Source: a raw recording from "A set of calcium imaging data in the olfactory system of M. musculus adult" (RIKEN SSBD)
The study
In vivo two-photon GCaMP imaging of the adult mouse olfactory system (sensory neuron cell bodies, their axon terminals in glomeruli, and mitral/tufted cells), comparing activity during nasal airflow and during odors at several dilutions.

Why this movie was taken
It is one of many recordings in the collection, not chosen for what it shows. A tracheotomized mouse gets guaiacol 1:1000 (read from the file label) for 12 s under artificial sniffing, one cycle per 0.6 s (inferred). GCaMP3 reports calcium in mitral/tufted cells, inferred to be dendrites in glomeruli. Both panels show the same 445 x 24 µm strip, 0.66 µm per pixel. Top: fluorescence in gray. Bottom: dF/F against the mean of 48-53 s; black no change, red +30%, yellow +80%, white +150% or more, blue -25%, cyan -50%. The 262 frames, 0.107 s apart, each average 3 scans and cover 48.0-75.9 s of an 81 s recording. Stimulus times were not recorded; onset near 55 s is inferred from sampled trials of the series. Detector offset is not subtracted and motion and bleaching are not corrected, so shifts can mimic signal.

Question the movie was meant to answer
Does fluorescence change around the odor exposure, where along the strip and when, and is any change related to the sniff cycle?

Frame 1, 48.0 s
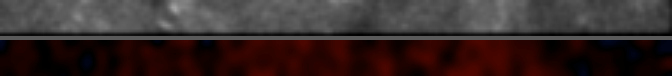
Mitral and tufted cells, the output neurons of the olfactory bulb, probably contribute the dendrites seen here. Each cell typically sends one apical dendrite into a single glomerulus, where its tuft receives glutamate from axons of sensory neurons sharing one odorant receptor. Depolarization admits calcium through voltage-gated channels and NMDA receptors, and GCaMP3 brightens as it binds that calcium, while periglomerular and other interneurons restrain the tuft through inhibition. At 445 µm, the strip could cross several mouse glomeruli, so the uneven resting fluorescence, with brighter patches separated by dimmer gaps, may mark tufts and the tissue between them, although expression level and depth also matter.

Tracheotomy separates breathing from nasal airflow, so the experimenter sets the sniff rhythm. Sensory neurons can respond to airflow itself, partly mechanically, so guaiacol must be distinguished from an already rhythmic input.

The dendrites are now in the pre-odor state, assuming onset near 55 s. Fluorescence sits slightly above the 48–53 s mean across the middle of the strip and near it toward both ends, with no strongly active glomerulus. This weak, broad elevation could reflect a sniff phase, spontaneous activity, early bleaching or tissue motion; one frame cannot separate them.

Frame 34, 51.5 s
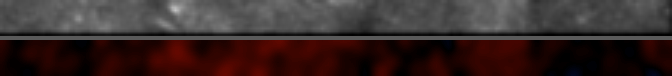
The mitral/tufted dendrites are already following the artificial sniff, well before the inferred odor onset. The middle stretch and the brightly resting far half of the patch beyond the dim gap rise and fall together every 0.60 s, between about -10 to -16% and +7 to +12% of the 48–53 s mean. The patch's half beside the gap and the outer end next to the middle stretch swing only about ±4–5%, and the flank beyond the patch about ±2%. The average over each cycle stays flat, so neither bleaching nor a steady elevation is involved.

A rhythm at the sniff rate, strong in two territories and weak between them, fits sensory axons driven by the airflow itself; in other rodent work airflow drives sensory axons in about half of glomeruli, to differing degrees (PMC13116878). Each inhalation would release glutamate onto tufts whose glomeruli carry airflow-sensitive receptors, and calcium would clear before the next.

Bright landmarks stay in place laterally. The outer end is as bright at rest as the middle stretch yet modulates half as much, which argues against a uniform axial movement, although movement could add to the swing.

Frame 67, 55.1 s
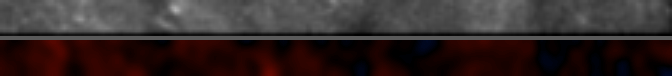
The mitral/tufted dendrites keep following the sniff at an unchanged strength, with no odor response yet. From 51.5 to 55.1 s the middle stretch swings between about -11% and +7% each 0.6 s, and the brightly resting half of the patch between about -13% and +10%, while the patch's half beside the gap and the flank beyond it stay within a few percent of the reference. At 54.2–54.3 s both leading territories are in an ordinary trough near -11%; by 54.5 s they are back above the reference, and at 55.1 s they are rising again through the reference mean.

Such constancy over several sniffs suggests steady airflow-driven receptor input balanced by calcium clearance in the tufts, with no adaptation or build-up at this drive. A regular movement of the tissue at the sniff rate remains possible, but it would have to spare the neighboring territories.

At the inferred onset, calcium is no higher than in earlier sniffs. Odor delivery, receptor transduction and GCaMP3's lag could all delay a visible response, if guaiacol drives these glomeruli.

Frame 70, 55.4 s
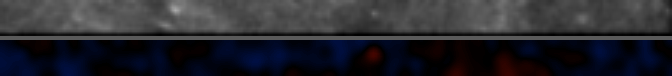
The mitral/tufted dendrites are in the falling phase of an ordinary sniff cycle, still without an odor response. The middle stretch goes from about +6% at 55.2 s to -4% at 55.4 s, and the brightly resting half of the patch from about +8% to +1%, with the outer ends dipping too. Falls of this size or larger end every earlier sniff at the same point in the cycle, so this one needs no special cause: receptor input wanes after the airflow, calcium is cleared from the tufts and GCaMP3 releases it. GCaMP3 signals in other excitable cells fall in roughly 0.2–0.25 s (PMC4630588), quick enough for a partial drop of this kind.

The low is, if anything, shallower than the usual trough near -11%, which gives no support to guaiacol-driven inhibition. A tiny bright spot beside the dim gap appears only at 55.4 s. As it lasts a single frame, it could be a passing focal change, noise or a very brief local transient, and says little about the tufts.

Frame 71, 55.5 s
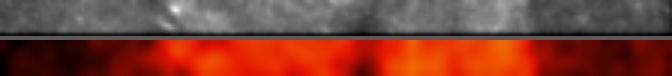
The mitral/tufted dendrites on both sides of the dim gap now light up together, the first large calcium rise and probably the start of the guaiacol response. In about 0.1 s the middle stretch climbs from near the reference mean to about +35%, and both halves of the separate patch to about +43%. The half beside the gap is the telling one: airflow alone barely moved it, yet it now rises as fast as the brightly resting half, so guaiacol is recruiting tufts that the sniff did not. The dim gap reaches about +20%, the flank beyond the patch +13% and the opposite outer end about +6%, with a sharp drop at the patch's far border.

These borders fit glomeruli whose sensory axons carry guaiacol-sensitive receptors and release glutamate nearly synchronously, depolarizing the tufts. The weaker flanking signal could be modest input or out-of-focus dendrites. The rise starts just where the running 0.6 s rhythm predicts the next upswing, so odor apparently arrived with a fresh inhalation after the 55.4 s trough. Landmarks hold their lateral positions, and the rise far exceeds the earlier sniff fluctuations, so motion alone is unlikely. Whether it lasts or repeats each sniff remains to be seen.

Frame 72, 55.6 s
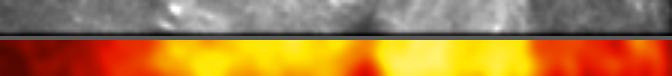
The tufts are still loading with calcium within what is probably the same sniff, and the response now reaches past the leading territories. The patch's half beside the gap goes from about +43% to +105%, overtaking the brightly resting half at about +85% and the middle stretch at about +75%. So the tufts least moved by airflow now lead the odor response. Because GCaMP3 lags calcium, this continued climb may partly be the indicator catching up with continuing receptor input.

The dendrites beyond the patch's far border climb from about +13% to +38%. They began in the same frame as the patch and rise in proportion to it, which suggests weaker rather than later input, for example a glomerulus with fewer or less sensitive receptors. The opposite outer end lags further behind at about +12–18%. Out-of-focus signal is possible in the flank, but the still-sharp border argues against simple spread from the patch. The dim gap rises too, yet remains below its neighbors.

Fine bright processes stand out more in the patch and at the far end while landmarks hold position, consistent with filling dendrites, though a small focal shift could add to it.

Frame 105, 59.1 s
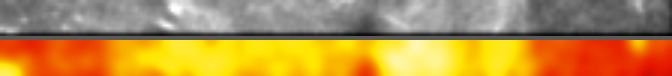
The mitral/tufted tufts now follow guaiacol sniff by sniff, peaking over the first two or three inhalations and then easing while odor is presumably still arriving. Calcium rises and falls every 0.6 s on a raised floor. In the patch's half beside the gap, the first sniff reaches about +140% at 55.8 s, the next two go past the +150% ceiling of the scale, and the trough between sniffs then sinks from about +140% to +103% by 59.0 s. The middle stretch falls from peaks of +113% to +97% and troughs of +72% to +58%; the far flank also sags. Receptor adaptation is the likeliest cause, since glomerular habituation to prolonged odor in other mice reflects reduced input from the sensory neurons (PMC4585128); interneuron inhibition may add to it.

The patch's brightly resting half stays weaker, across a sharp internal border, so the patch may hold two glomeruli or two subcompartments.

The slow outer end does not sag. It swings between about +41% and +76% from 56.9 s on, and its peaks come about 0.15 s after those of the middle stretch, although the two were in step before odor. Later or more prolonged receptor input would explain such a delay. A small process at its edge climbs to about +80% by 57.3 s and stays bright, though axial drift could have brought it into focus.

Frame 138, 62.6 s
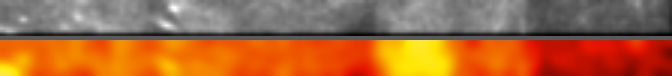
The mitral/tufted tufts decline slowly and in parallel while each sniff still drives a full calcium swing, probably with guaiacol still flowing. Averaged over a sniff, the middle stretch goes from about +75% to +62%, the patch's gap-side half from +125% to +104% and its brightly resting half from +84% to +69%. Each loses roughly a sixth of its signal, and the far flank loses a similar share. Within the sniffs the swings stay about as large: the middle still runs between about +80% and +40% near 62 s, so its low values, such as at 60.8 and 62.6 s, are troughs rather than steps down.

A proportional loss across territories of very different strength fits a shared cause upstream, such as adaptation of the sensory neurons. Unequal inhibition between glomeruli would be expected to change their ratios, which it does not visibly do here.

The slow outer end is the exception. It holds near +55–58% on average, its edge process stays bright, and its peaks remain about 0.2 s behind those of the middle stretch. Bleaching or a general loss of odor supply therefore cannot explain the decline elsewhere. Input that keeps building there could be offsetting adaptation, though slow axial drift could contribute.

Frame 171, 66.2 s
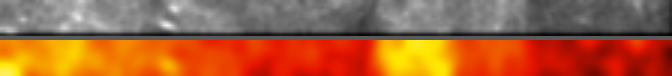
The slow outer end now overtakes the middle stretch while guaiacol is probably still flowing. Its average over a sniff climbs from about +56% to +71% near 65 s, with a peak of about +80% at 64.9 s, then eases to about +63% by 66 s. The middle stretch meanwhile changes little, from about +61% to +57%, still swinging between +72–79% and +35–39% with every sniff. The stronger territory ends close to a dim gap in resting fluorescence beside two bright processes, suggesting a separate, slowly recruited glomerulus. Slow odor buildup, lower receptor sensitivity or gradual release from interneuron inhibition could produce such a delay; in other mice, glutamate input to some glomeruli likewise builds over successive inhalations while others adapt (PMC8059884). Fine processes at this end vary in brightness, so axial drift may contribute.

The outer end's own sniff rhythm is weak and peaks about 0.2 s after the middle's, as slower or later input would do.

The patch's gap-side half falls only from about +105% to +94%, its brightly resting half from +65% to +59%, and the far flank stays near +30%. The decline has therefore largely given way to a plateau, so adaptation appears incomplete. Opposite trends between territories argue against bleaching or a shared loss of odor.

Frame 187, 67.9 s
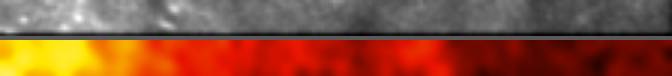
The mitral/tufted dendrites go through their last odor-driven sniffs, followed by what is probably the end of odor delivery. The middle stretch swings between about +34% and +72%, high at 66.5 and 67.0 s and low at 66.8 and 67.4 s, with both halves of the patch and the far flank in step. The 67.1 s peak is the twentieth in the patch's gap-side half since 55.5 s, and twenty 0.6 s sniffs make the stated 12 s of odor.

The gap-side half then fails to rebound: it falls from about +113% to +30% by 67.9 s, with a time constant near 0.5 s, as tufts would when receptor input stops and calcium and GCaMP3 relax. The far flank falls to about +12%. At 67.6 s the middle stretch still beats, to about +50%, driven by airflow or residual guaiacol. The patch's brightly resting half, which airflow alone moved before odor, shows almost no beat then and sinks to about +14%. Something holds back its airflow response for that sniff, perhaps adaptation or inhibition left over from the odor.

The slow outer end does not fall but reaches about +83–89%. Its peaks at 66.8, 67.2 and 67.8 s trail those of the middle by 0.2–0.3 s, so it is high when the others dip; delayed input or phase-shifted inhibition could do this. Fine processes vary too, so axial motion may contribute.

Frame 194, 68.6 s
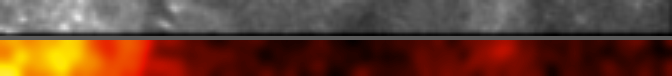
The tufts are shedding guaiacol-driven calcium, but a rhythmic input, probably airflow, again reaches some of them. The middle stretch falls to about +16% by 68.0–68.1 s, and the brightly resting part of the patch to about +5%, its lowest since the odor began. Both jump at 68.3 s, to about +34% and +42%, then fade by 68.6 s. The middle's previous high at 67.6 s is one sniff earlier, so the patch missed one beat and then resumed.

The part of the patch nearer the dim gap and the far flank barely join this rise and keep decaying. The two territories that beat again are the same two that followed the sniff most strongly before odor, which makes airflow a better explanation than residual guaiacol. The sharp divide supports separate glomeruli or compartments, one fed by airflow-sensitive input and its neighbor mainly by odor.

The slow outer end dims only from about +89% to +68%, suggesting persistent receptor input or prolonged tuft depolarization. It steps down as the others rise, which could be a delayed response or phase-shifted inhibition. Its fine processes also change contrast, however, so axial motion may exaggerate this opposition.

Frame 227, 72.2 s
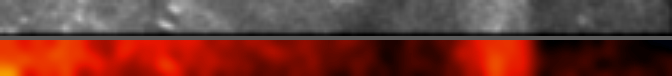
The tufts have returned to the airflow pattern seen before odor, now with larger beats. From 69.0 s the patch's brightly resting half rises to about +57–65% and falls to about +21–33% on every 0.6 s sniff, and the middle stretch moves with it between about +12–16% and +36–46%. The beat grows over the first couple of sniffs, from the +42% peak at 68.3 s, then holds steady to 72.2 s. Before odor the same half swung by only about 23 points, against 35–40 now, and around a lower level. Release from adaptation or inhibition could enhance the response to airflow; residual guaiacol is less likely, because the patch's gap side, strongest during odor, stays near +5–15%, as does the far flank. The reversed ranking strengthens the separate-compartment reading.

Meanwhile the slow outer end clears its calcium gradually, from about +68% at 68.6 s to half its 68 s peak by 70.0 s and +31–37% by 72 s, except for a brighter corner. It outlasts the gap-side half by over 2 s and decays several times more slowly, which suggests lingering odor at its receptors or prolonged local excitation. Its weak ripple is nearly opposite to the middle's at first and has become hard to see by the end; axial motion remains possible.

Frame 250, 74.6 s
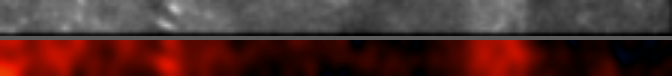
The mitral/tufted dendrites keep up a strong post-odor rhythm, probably driven by nasal airflow, in the same two territories. The patch's brightly resting half peaks at about +50–60% on every 0.6 s sniff, for example at 72.6, 73.1 and 73.8 s, and falls to about +20–25% between, as at 73.4 and 74.6 s. The middle stretch moves with it, between about +34–41% and +7–13%. Both sink slightly by 74.6 s while the beat keeps its size, so the lingering floor of calcium is fading more than the input.

The patch's gap side and far flank, strongly driven during odor, stay within about +10% while their neighbors swing. Airflow-responsive receptors apparently feed separate glomeruli or compartments. Steady landmarks and these borders argue against a field-wide artifact, though axial motion could add to the swings.

The slow outer end drifts from about +36% to +19%, still clearing calcium. Its ripple is now too small to tell from noise, so whatever delayed its beat during odor, a late input or phase-shifted inhibition, has faded with the odor response.

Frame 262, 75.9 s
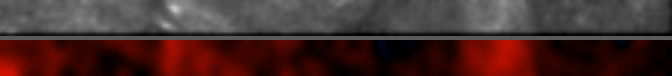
The mitral/tufted dendrites end the recording still following the sniff. The middle stretch and the patch's brightly resting part are low at 74.6, 75.3 and 75.9 s and high at 74.9 and 75.5 s, in step with the 0.60 s rhythm that has run through the post-odor period.

Each cycle rises over about 0.25–0.3 s and falls over about 0.3 s, as expected if a brief burst of airflow-driven receptor input loads the tufts and calcium clearance plus GCaMP3 unbinding dim them; the indicator's own lag rounds the rise. The middle swings between about +7% and +30–34%, the patch between about +20% and +47–53%. The patch peaks slightly later and holds its peak a little longer, perhaps from later or more prolonged input.

The patch's gap side and the far flank barely participate, staying below about +10%, which makes tissue motion alone unlikely, although breathing movements could contribute. The slow outer end fades from about +19% to +9%, with a brighter corner near +20%, and shows no clear opposition to its neighbors.

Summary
Mitral and tufted cells receive glutamate from olfactory sensory axons in glomeruli; the resulting depolarization lets in calcium, which GCaMP3 reports. From 48 to 55.4 s the middle stretch and the brightly resting half of the patch already pulse with every 0.6 s sniff, by about ±10%, as airflow-driven input would do. At 55.5 s most territories rise together, and the patch's half beside the gap, barely moved by airflow, takes the lead. It passes +150% at 56.2–57.6 s and then declines over several seconds toward a plateau, roughly in proportion to its neighbors, which fits receptor adaptation. Every territory keeps its sniff rhythm on this raised floor. The slow outer end climbs instead, to about +80% at 64.9 s. After the twentieth odor sniff, at 67.1 s, the gap-side half collapses with a time constant near 0.5 s, while the outer end peaks at 68 s and takes until 70 s to halve. From 68.3 s the middle stretch and the brightly resting half beat with the sniff again, larger than before odor, until 75.9 s.

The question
The movie largely answers it. Fluorescence clearly rises at 55.5–55.6 s across most of the strip but unequally: strongest in the patch's gap-side half, weaker in the far flank and slow in the outer end. The response covers twenty sniffs, or 12 s, as stated for guaiacol, although stimulus times are inferred. The change is related to the sniff cycle: a 0.60 s rhythm is present before, during and after odor, and the odor rise begins at the upswing predicted by the earlier rhythm. Three repeat trials of the same odor and field show the same pattern, each with its onset at nearly the same sniff phase. Without an airflow trace or an odor-free trial, the movie cannot separate airflow from other events locked to the sniff, or exclude some axial motion, though landmarks show no lateral shift beyond a fraction of a micrometer.

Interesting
1. The slow outer end responds late, outlasts its neighbors by over 2 s and, during odor, peaks about 0.15–0.25 s after the middle stretch within each sniff, although it was in step before odor. It may be a glomerulus with less sensitive receptors, lingering odor or prolonged local excitation. I am confident of the time course, which repeats across trials, less of the cause. Varying concentration, imaging the sensory axons and tracking focus would test it.

2. The patch's two halves separate odor from airflow: the gap side leads during guaiacol but is nearly flat before and after it, while the brightly resting half pulses with airflow on both sides of the odor. They are probably two glomeruli or subcompartments; I am confident of the difference. Mapping glomerular borders anatomically and comparing odor with odorless air would test it.

3. As odor ends, the brightly resting half misses about one beat at 67.6 s and then beats about one and a half times as strongly as before odor. Both features recur in the repeat trials. Lingering inhibition or adaptation followed by its release could explain them; residual odor might contribute. My confidence is high for the change and low for the cause. Sham-odor trials, longer recordings and blocking GABA receptors would help.

